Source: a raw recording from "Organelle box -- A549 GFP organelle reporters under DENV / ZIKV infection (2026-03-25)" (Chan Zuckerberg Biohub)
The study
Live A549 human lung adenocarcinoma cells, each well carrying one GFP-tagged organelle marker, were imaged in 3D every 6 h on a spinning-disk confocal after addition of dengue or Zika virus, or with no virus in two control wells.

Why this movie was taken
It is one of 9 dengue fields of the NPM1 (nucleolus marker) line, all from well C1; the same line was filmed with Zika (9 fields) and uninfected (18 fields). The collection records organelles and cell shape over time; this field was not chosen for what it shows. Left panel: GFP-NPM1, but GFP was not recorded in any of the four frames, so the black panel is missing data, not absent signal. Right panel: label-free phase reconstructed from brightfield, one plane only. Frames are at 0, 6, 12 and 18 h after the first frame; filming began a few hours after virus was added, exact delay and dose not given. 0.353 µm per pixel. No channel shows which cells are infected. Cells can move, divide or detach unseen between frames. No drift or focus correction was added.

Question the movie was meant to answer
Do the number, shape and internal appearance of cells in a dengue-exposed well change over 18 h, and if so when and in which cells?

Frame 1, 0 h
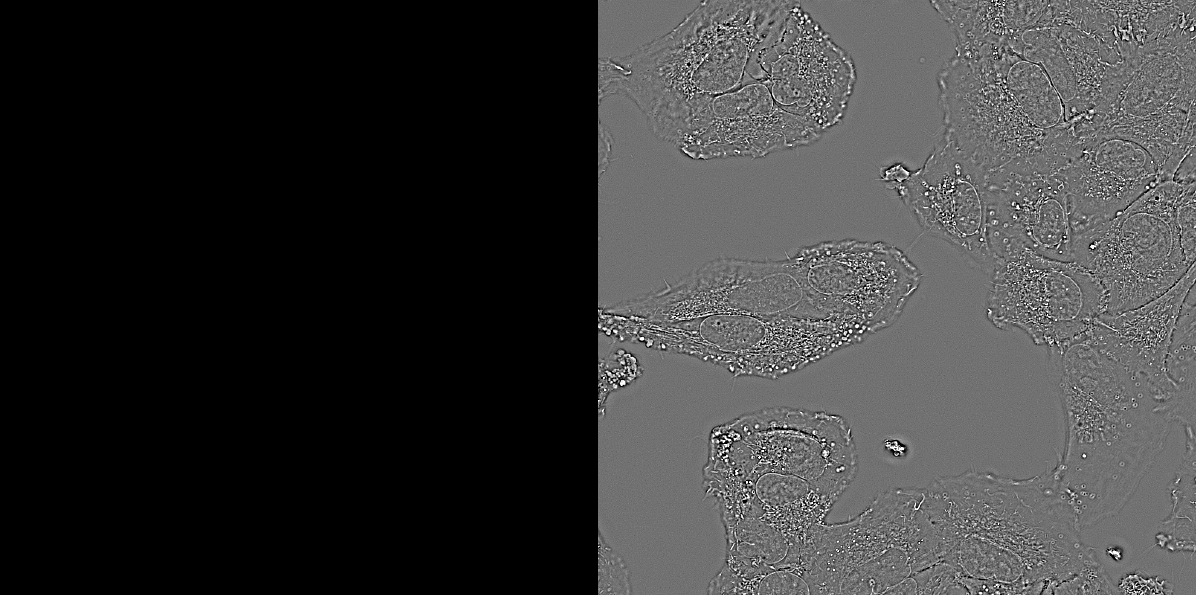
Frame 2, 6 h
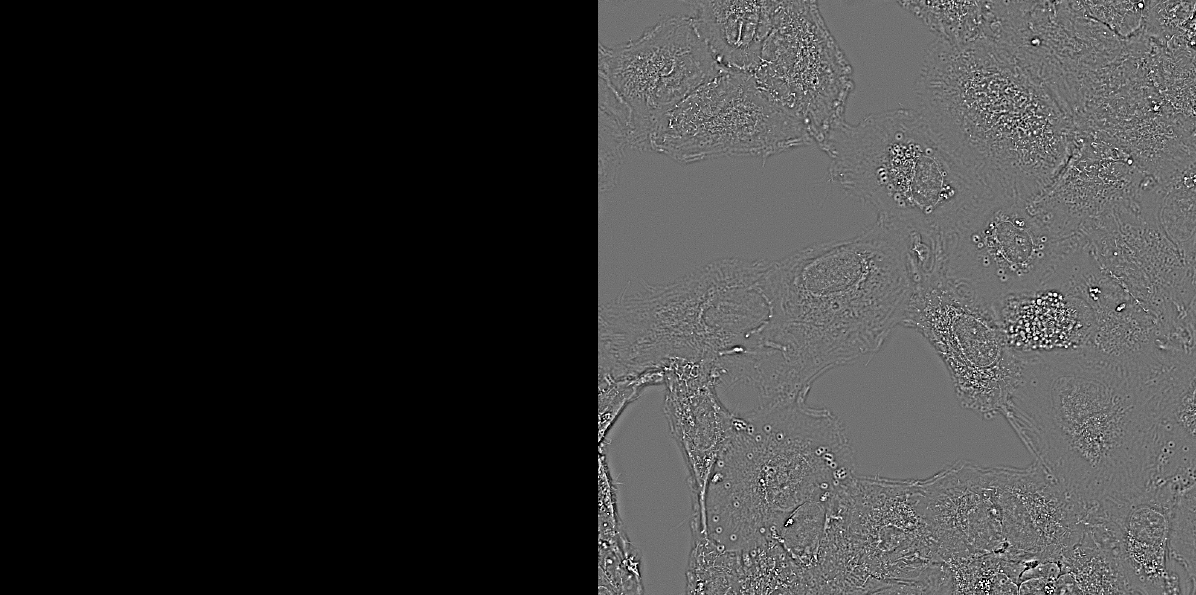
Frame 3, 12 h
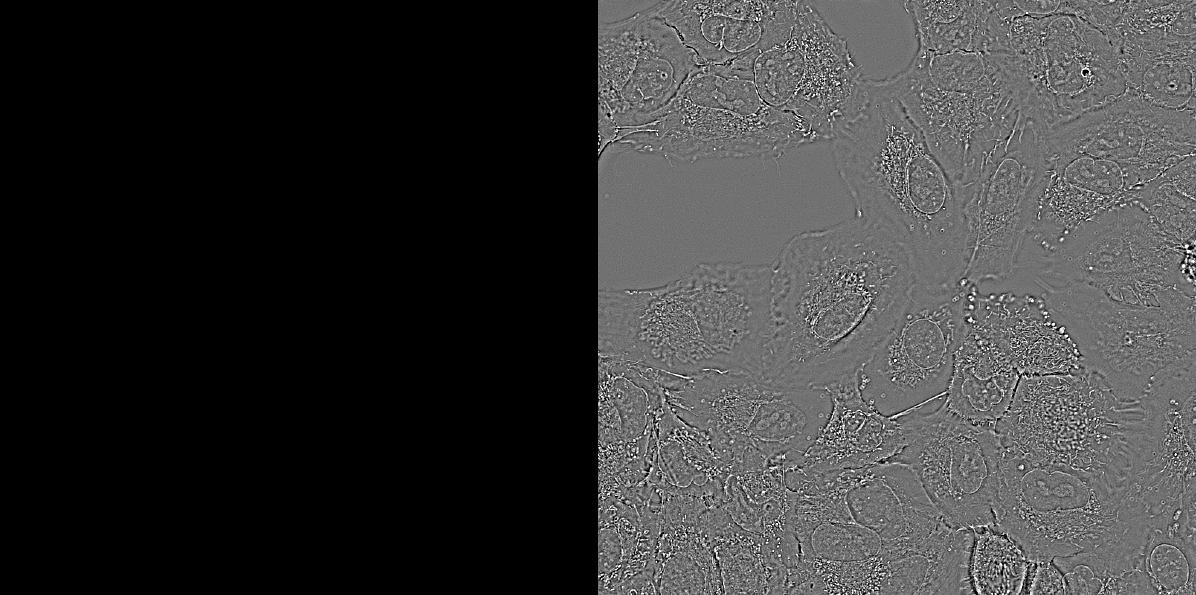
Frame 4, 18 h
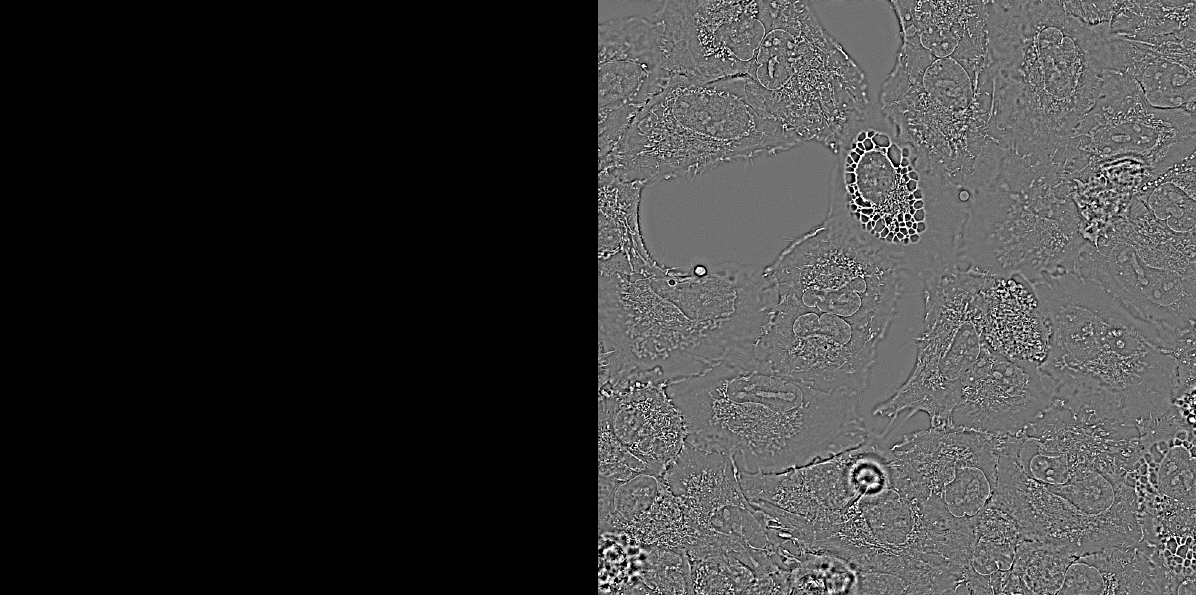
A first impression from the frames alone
A spread cell fills with foam-like vacuoles around an intact nucleus within 6 h. Seen: at 12 h the probable same cell has fine granules, mainly on one side of its nucleus. At 18 h thin-walled vacuoles, pressed into polygons like foam, ring the nucleus. The nuclear outline and thin spread margin persist, so the cell is not simply rounding up and dying. Known: swollen macropinosomes, endolysosomes or ER can all vacuolate cells, and Zika does so through the ER in other cells, whereas A549 cells infected with dengue have been reported to look normal at 28 h. Inference: a rapid failure of membrane or fluid balance in this cell, from infection, a bystander response or unrelated stress. Three uninfected fields lacked such a cell, but so did a second dengue field.

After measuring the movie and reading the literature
Foam-like vacuoles fill a few dengue-well cells
At the last time point (18 h) of one dengue-exposed lung-cell well, 3 of roughly 115 cells, in 2 of 3 fields, had a foam of apparently fluid-filled bubbles around an intact nucleus; none was seen in two uninfected fields or one Zika field, but that is too little to blame the virus.

The tests that would decide cause cannot be run here: no infection stain, organelle marker, z-stack or second dengue well. The available comparison is not significant (p = 0.4 by field).

What is seen is clear. A549 cells normally carry fine granules around the nucleus and a flat margin. At 18 h one such spread cell is full of foam: thin shared walls around dark polygons, median 2.6 µm and up to 5.3 µm across, around an intact nucleus. A second lies at the right edge of the same frame, missed by the first reader. A third is in DENV_5. That makes 3 of about 115 cells in three dengue fields of one well, against 0 of about 65 in two uninfected fields and 0 of about 33 in one Zika field (rough unblinded eye counts). None was seen before 18 h.

Several measurements weaken this. The detector depends on threshold and scores the two weaker foamy cells poorly. Foam pasted into control frames is recovered at full strength and with slight blur, but lost with 0.8 px blur or half contrast, and uninfected frames are softer. DENV_1 has none.

I infer true vacuoles (about 0.9): droplets here are separate spheres, and defocus makes isolated rings, not polygons with shared walls beside sharp nuclei. The panel is one plane, neither projected nor averaged; filtering and clipping may exaggerate the walls but would not foam selected cells. The polarity test that might have proved fluid contents was inconclusive. 'Within 6 h' rests on a probable match across 18 µm.

Cause and organelle are untested. Dengue-linked damage, direct or bystander, gets about 0.5; virus-independent stress about 0.45. The dengue well does show blebbing clumps at 18 h, and Zika vacuolates other human cells. Against it, A549 cells wholly infected with dengue-2 reportedly looked unchanged at 28 h. Dilated ER is a lead only; endolysosomes or macropinosomes are as likely.

The record does not mention this. The nearest paper I opened, on Zika in human myoblasts, reports paraptosis-like vacuolation; dengue-exposed monocytes also vacuolate. What is left as new is a rare sighting in dengue-exposed A549 cells, with infection unproven. Blind scoring of all 36 NPM1 fields is the next step.

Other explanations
1. Virus-independent stress or well effect (medium, light, density, clone), about 0.45. For: rare, one well, non-significant counts, no infection label. Against: not seen in two uninfected wells, but only one field of each was scored. Not excluded.
2. Endolysosomal (PIKfyve-loss type) or macropinosome (methuosis) swelling as the organelle of origin, about 0.5 combined, compatible with either cause. For: a known phase-lucent vacuole type, drug-inducible in A549 (abstracts). Against: by eye some DENV_5 lumens are long and angular; my attempt to measure their length by segmentation failed, so this is weak.
3. Lipid droplets or defocused solid granules, about 0.06. Droplets elsewhere are separate spheres, and defocused ones isolated rings or dots. The grey-level polarity test was inconclusive, so a z-stack is still needed.
4. Apoptotic blebbing or an overlying rounded cell, about 0.03: nucleus in focus and margin spread, unlike the clumps in a check.
5. Wrong cell match from 12 to 18 h, about 0.2. It removes 'within 6 h' for this cell, not the foam. In DENV_5 a probable same cell also lacks foam at 12 h.

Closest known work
Nearest opened: PMC7508361 (passages), Zika in human myoblasts: strong vacuolation with a caspase-independent, paraptosis-like effect by electron microscopy at 48 h. Same: flavivirus, vacuolated human cells. Different: virus, cell type, frequency, proof of infection. Left as new: only the sighting of rare foamy A549 cells in a dengue-exposed well, with infection of those cells unproven.
PMC8121593 (opened, passages): dengue-exposed blood monocytes, 83% vacuolated against 24% mock at 24 h, linked to TNF-alpha. Same virus; different cells.
PMC9555206 (opened, passages): vacuoles in 217 of 247 Zika-positive neural progenitors; far commoner than here.
PMC7697661 (opened, passages): vacuoles, called autophagic, in Zika-infected neural progenitors.
PMC3966871 (opened, passages): dengue-2 in A549 at 28 h, no obvious morphology difference (data not shown). Same cells, apparently opposite; rare cells could be missed.
PMC5470047 (not opened, unavailable; known through): Zika, massive ER-derived vacuoles in HeLa, fibroblasts, astrocytes.
PMC9267113 (abstract only): drug-induced methuosis in A549, no virus.

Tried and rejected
A stricter detector found the main cell but not a cluster in the visible DENV_5 cell; the rim-based version recovered 11 voids there but just 1 clustered, and higher thresholds lost most. Spike-in recovery fails with modest blur or half contrast.
Field overlap by phase correlation: peaks of 6-7 SD for DENV_1 and DENV_5 against the main field, 273 for one image against itself. That control is ideal, so small overlaps are not excluded; the foamy cells differ in shape.
Grey-level polarity as a vacuole-versus-droplet test was inconclusive: the phase is high-pass filtered and a large lumen's centre returns to background, 119 against 113; bright and dark blob counts in frame 4 outside the foam are similar, 52/48.
Lumen length in DENV_5 could not be segmented; my earlier figure of about 15 µm is withdrawn. My earlier statement that frame 2 is softest in 5 of 6 fields is corrected to 6 of 6.
Processing: there is no projection or time averaging in this panel (single plane). Reconstruction from brightfield, filtering and display clipping to 0-255 can exaggerate wall contrast and hide the third dimension, but would not make foam in selected cells beside normal sharp ones. The single plane can hide foam elsewhere.
Folders other8 and other10 appeared in /data though I had not opened them; having used my five openings, I did not read them. The remaining fields are unscored.

